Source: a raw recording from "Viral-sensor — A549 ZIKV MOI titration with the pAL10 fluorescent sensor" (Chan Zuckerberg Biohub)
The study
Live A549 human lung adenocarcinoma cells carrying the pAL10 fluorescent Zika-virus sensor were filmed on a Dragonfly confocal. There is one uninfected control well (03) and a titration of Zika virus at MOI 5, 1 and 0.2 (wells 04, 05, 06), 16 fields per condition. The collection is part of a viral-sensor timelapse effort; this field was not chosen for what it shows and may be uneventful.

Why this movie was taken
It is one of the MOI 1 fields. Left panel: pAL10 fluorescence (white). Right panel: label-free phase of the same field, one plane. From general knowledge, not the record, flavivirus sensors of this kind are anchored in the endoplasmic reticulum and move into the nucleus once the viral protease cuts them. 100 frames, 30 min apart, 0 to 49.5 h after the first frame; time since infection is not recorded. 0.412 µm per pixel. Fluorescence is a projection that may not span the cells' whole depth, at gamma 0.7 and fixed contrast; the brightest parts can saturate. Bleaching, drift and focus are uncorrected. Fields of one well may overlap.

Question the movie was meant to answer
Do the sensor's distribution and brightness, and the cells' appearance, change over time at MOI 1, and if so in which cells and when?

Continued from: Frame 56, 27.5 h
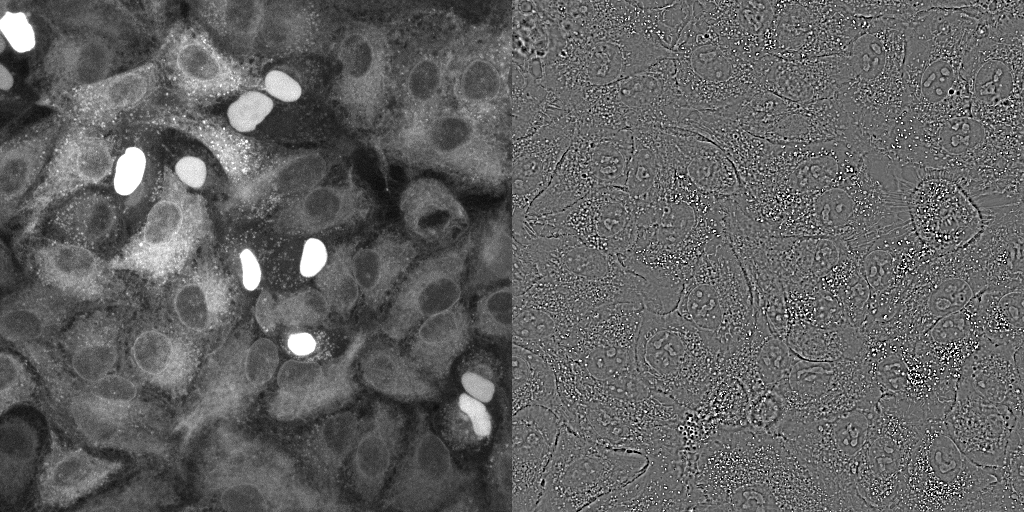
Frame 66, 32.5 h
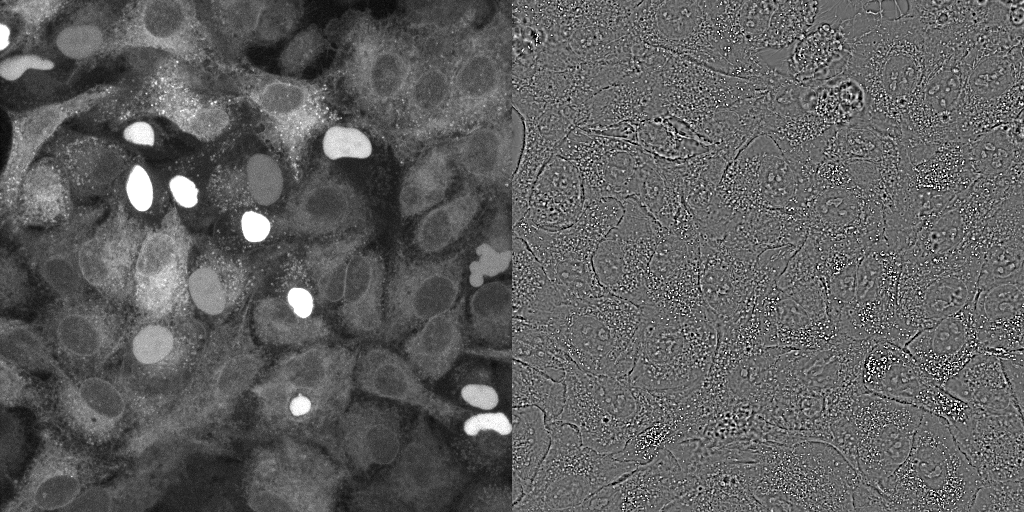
A second group of cells now switches on viral protease activity, roughly 15 h after the first responders. Beside the low-expressing responders, a dim cell's dark nucleus evens out at 28.5 h and outshines its cytoplasm by 30 h. Two cells below-left keep rimmed nuclei until about 29 h, then fill smoothly by 31 h; an upper-left cell evens by 28.5–29 h and brightens to 31 h. None visibly rounds first, so cleavage and import fit better than mitotic mixing. Timing and clustering suggest spread from earlier infected cells, though slow primary infections remain possible. The lobed nucleus at the right edge migrated in.

The lower elongated responder's site regains a small bright nucleus from 28.5 h, which enlarges, fitting a mitotic cell or one daughter that had sat beyond the imaged depth. One central nucleus likewise shrinks away by 29.5 h, just as the immigrant reaches it; a small nucleus reappears beside the immigrant at 30.5 h. The immigrant never rounds or loses its signal, so return into depth fits better than division.

At 32 h one upper low-expressing responder's nucleus has shrunk among coarse phase blebs, and by 32.5 h its signal is lost beside a rough, rounded body: probably death, with mitosis less likely. The dark-bar cell divided into dark-nucleus daughters.

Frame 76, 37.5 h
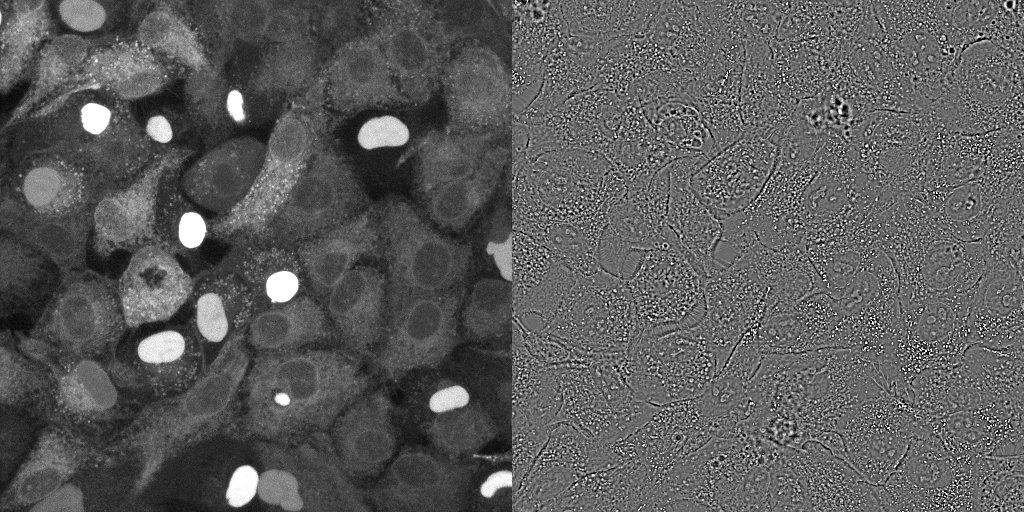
Viral protease activity is still recruiting cells, and the second group is now well established. The two below-left responders keep importing cleaved pAL10: their nuclei brighten steadily from 32.5 h, the lower one nearing saturation. Two more cells at the left probably switch. One, previously bright in the cytoplasm, has a smooth, brighter nucleus by about 36 h; the other loses its dark, rimmed nucleus as it fills. Neither visibly rounds first.

A dim second-group cell keeps its filled nucleus until 36.5 h, when it indents; by 37.5 h a faint, even signal fills an oval body. This fits envelope breakdown at mitotic entry, though nuclear rupture is possible. Beside it, an uncleaved bright cell rounds around a sensor-free zone, probably chromosomes.

The upper low-expressing responder leaves no bright daughters, while rough bodies there shrink to a small cluster, favouring death. Central saturated nuclei shrink, bend or vanish and return, probably through squeezing or movement out of the imaged depth. The bright nuclei at the lower edge moved in.

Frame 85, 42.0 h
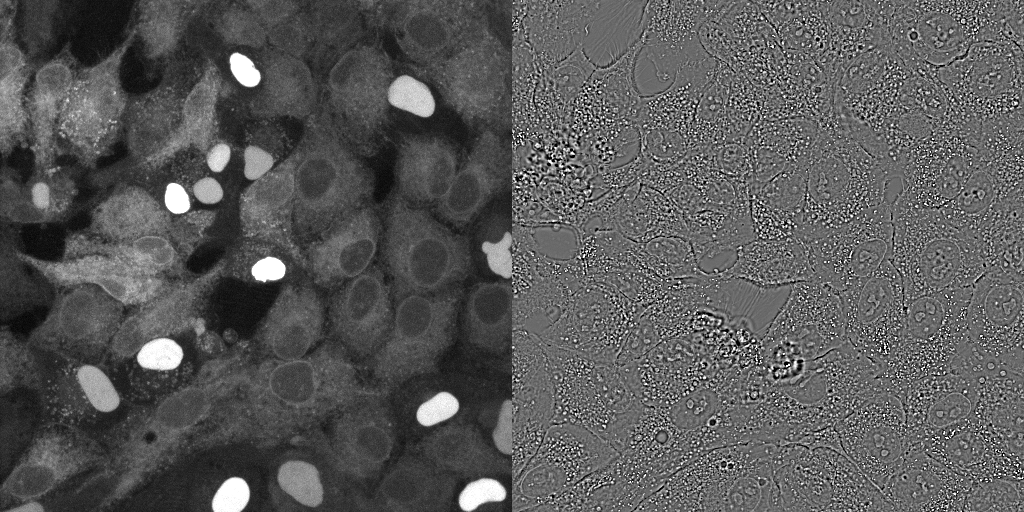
Some protease-positive cells now die while others still divide. At 38 h the small bright nucleus at the lower elongated responder's site collapses to a speck as a coarse, rough mass appears in phase, and it does not return. The upper of the two below-left responders develops large, phase-clear vacuoles by 39 h; its nucleus is pushed aside by 41 h, and by 42 h its nuclear pAL10 is gone, leaving dim fragments, a rough body and an opening. In other work, Zika causes ER-derived vacuolation and paraptosis-like death [PMC6971992], which fits here, though this sensor does not identify the vacuoles' membranes. A saturated upper-left responder collapses faster: its nucleus is intact at 40.5 h, but by 41 h its signal is lost and a bubbly mass remains, favouring lysis. The neighbouring left responder's nucleus indents, then becomes small; condensation or squeezing is possible. Infection is the likely cause of these losses, but the movie does not report it.

The faint oval cell was mitotic, not ruptured: two bodies at 38 h become daughters with filled nuclei by 39 h. The uncleaved bright cell also divides by 38 h, but its daughters regain rimmed nuclei. Many right-hand cells remain uncleaved.

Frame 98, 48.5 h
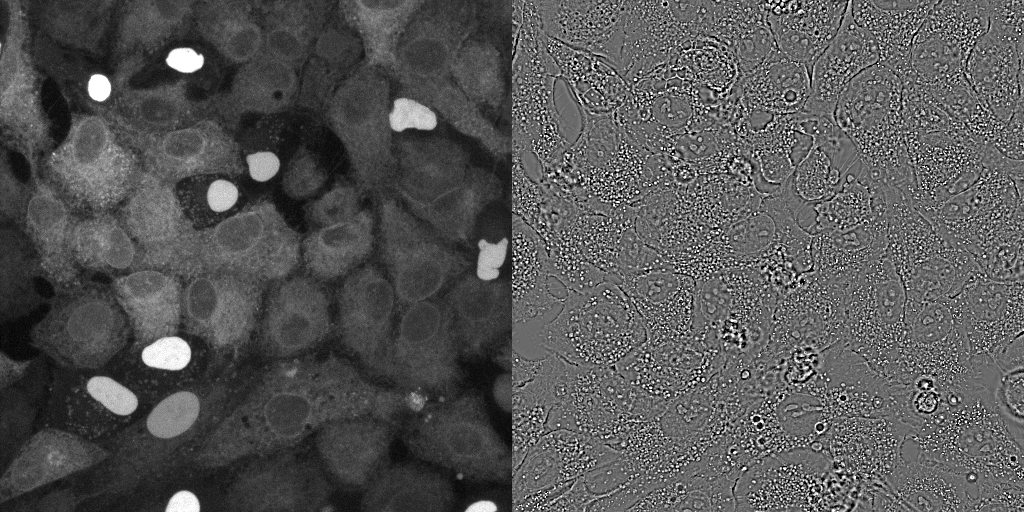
The field is now a balance of new protease activity, accelerating loss of established responders and continued division. The small left nucleus noted at 42 h vanishes by 42.5 h beside a rough mass, so it was probably condensing, not merely squeezed. A lower-edge nucleus is lost by 43.5 h, where a large bubbly mass appears in phase, and by 44 h one central-cluster nucleus has shrunk away. By 46.5 h the saturated nucleus at the former gap and the lower-right one are replaced by fragments and rough bodies. Loss of nuclear pAL10 with such remains favours lysis, probably infection-driven, and near the former gap uncleaved neighbours cover the space.

Cleavage still recruits: a lower sheet cell's darker nucleus evens out by 44 h, outshines its cytoplasm by 45 h and keeps brightening without rounding. One saturated responder migrates through the upper-left sheet, so cleavage need not abolish motility. The upper saturated nucleus turns irregular beneath concentric, bubbly phase structure, possibly early vacuolation.

Uncleaved cells still cycle: a large cell beside the central pair pulls in around a sensor-excluding zone at 48 h, probably chromosomes, and is two cells by 48.5 h. Most other cells keep rimmed, darker nuclei, so spread remains incomplete.

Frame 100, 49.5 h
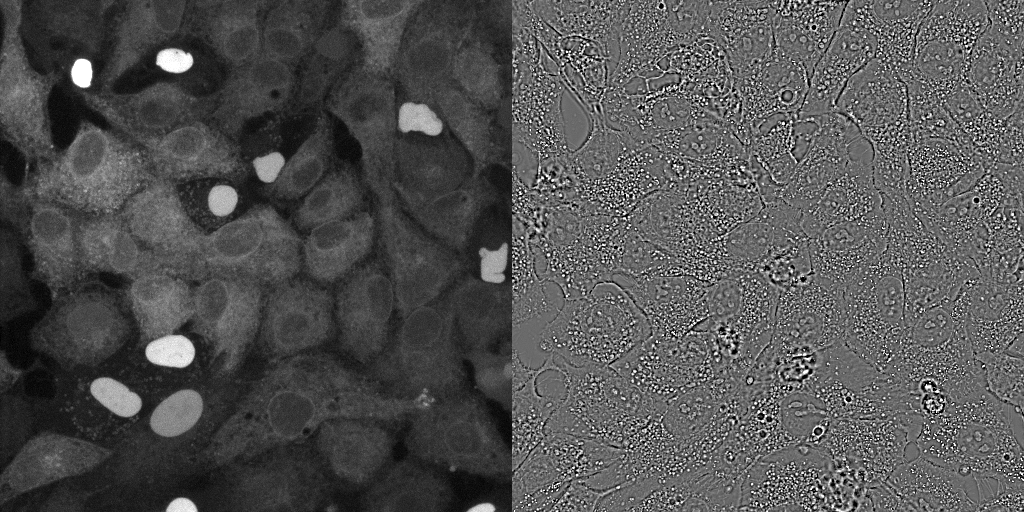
Cleaved cells hold steady over this last hour: every nucleus filled with pAL10 stays bright, with no convincing new switch or lysis. The central responder shows the late state clearly, a smooth bright nucleus in dark, puncta-dotted cytoplasm, as expected when the ER-bound pool is nearly used up. Its partner's nucleus becomes angular, probably squeezed by a new daughter cell spreading against it.

Beside the upper saturated nucleus, the concentric phase structure opens into larger clear compartments, which strengthens the vacuolation reading. The nucleus itself keeps its bright, slightly notched oval shape, so it has not collapsed. The upper-left responder keeps migrating.

Uncleaved cells remain active: both daughters of the division at 48–48.5 h beside the central pair respread and regain rimmed, darker nuclei by 49–49.5 h, again showing that mitosis alone does not leave sensor in the nucleus.

At MOI 1, then, the sensor switched cell by cell from about 13 h, with another cell at about 20 h and a second group from about 28 h. Division and migration continued alongside later losses, and many cells remain uncleaved. Without infection time, spread and slow primary infection cannot be separated.

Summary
A549 cells hold pAL10 at the ER, giving a reticular cytoplasm and darker, rimmed nuclei. Zika NS2B-NS3 protease probably cuts the sensor there, and the released part enters the nucleus and builds up as the ER pool declines. From 0 to 12.5 h, the cells mainly migrated, divided (the first already in mitosis at 0.5 h) and closed the gaps, and mitosis mixed the sensor only briefly. The first convincing responders appeared at 13–14 h, one of them possibly filling by 12.5 h, and at least eight were present by 17.5 h, including low-expressing cells. One more switched at about 20 h, a second group from about 28 to 38 h, and another cell at 44–45 h. Nuclear filling took roughly one to a few hours and usually persisted. Several responders divided (about 18–20, 23 and 38 h, and probably 25–28 h), and the first three kept clearly positive daughters. Probable deaths began around 32 h and became more frequent from 38 to 46.5 h, when lost nuclear signal coincided with rough or bubbly remains. Some positive cells entered by migration, and many cells stayed uncleaved and dividing to the end.

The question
Partly answered. The sensor's distribution clearly changes, cell by cell. At 0 h nuclei are mostly darker and rimmed; at 12.5 h the lower elongated cell is only suggestive; at 19 h several nuclei outshine depleted cytoplasm; at 32.5 h the second group is evident; at 49.5 h responders sit among rimmed-nucleus neighbours. Brightness rises in responder nuclei and falls in their cytoplasm, but saturation and bleaching prevent measurement. Appearance changes late, with vacuoles from 39 h and rough or bubbly remains through 49.5 h. Sampled frames of three uninfected fields show no persistent, smoothly filled bright nuclei, so filling goes with infection, although those cells are sparser and dimmer. Small rough masses also occur in an uninfected field, so remains alone do not prove viral death. This field cannot separate spread from slow primary infection or give a responding fraction, because infection time is unknown and cells move and divide.

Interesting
1. Responders divide and their daughters are positive again within about an hour. Infection could therefore expand by inheritance as well as spread. I am fairly confident for the divisions at 18–20 and 38 h, less so for 25–28 h, when the cell left the imaged depth. Lineage tracking with a nuclear marker and viral RNA or NS3 staining would test inheritance, and distinguish continued protease activity from re-import of sensor already cleaved.

2. Loss of responders takes different courses: one vacuolates over about three hours (39–42 h), another collapses within half an hour (41 h). This could reflect paraptosis-like versus lytic death, or different stages of one process. Confidence is moderate, since mitosis and movement out of the imaged depth also erase the nuclear signal for a time. ER-membrane, caspase and membrane-integrity dyes, with inhibitors and z-stacks, would help.

3. Uncleaved cells sit beside responders for many hours. Interferon protection, low viral input or delayed entry could explain this. The pattern is clear, but its cause is a guess. Viral RNA and interferon-response staining, JAK inhibition, and a neutralising antibody added after inoculation would separate them.

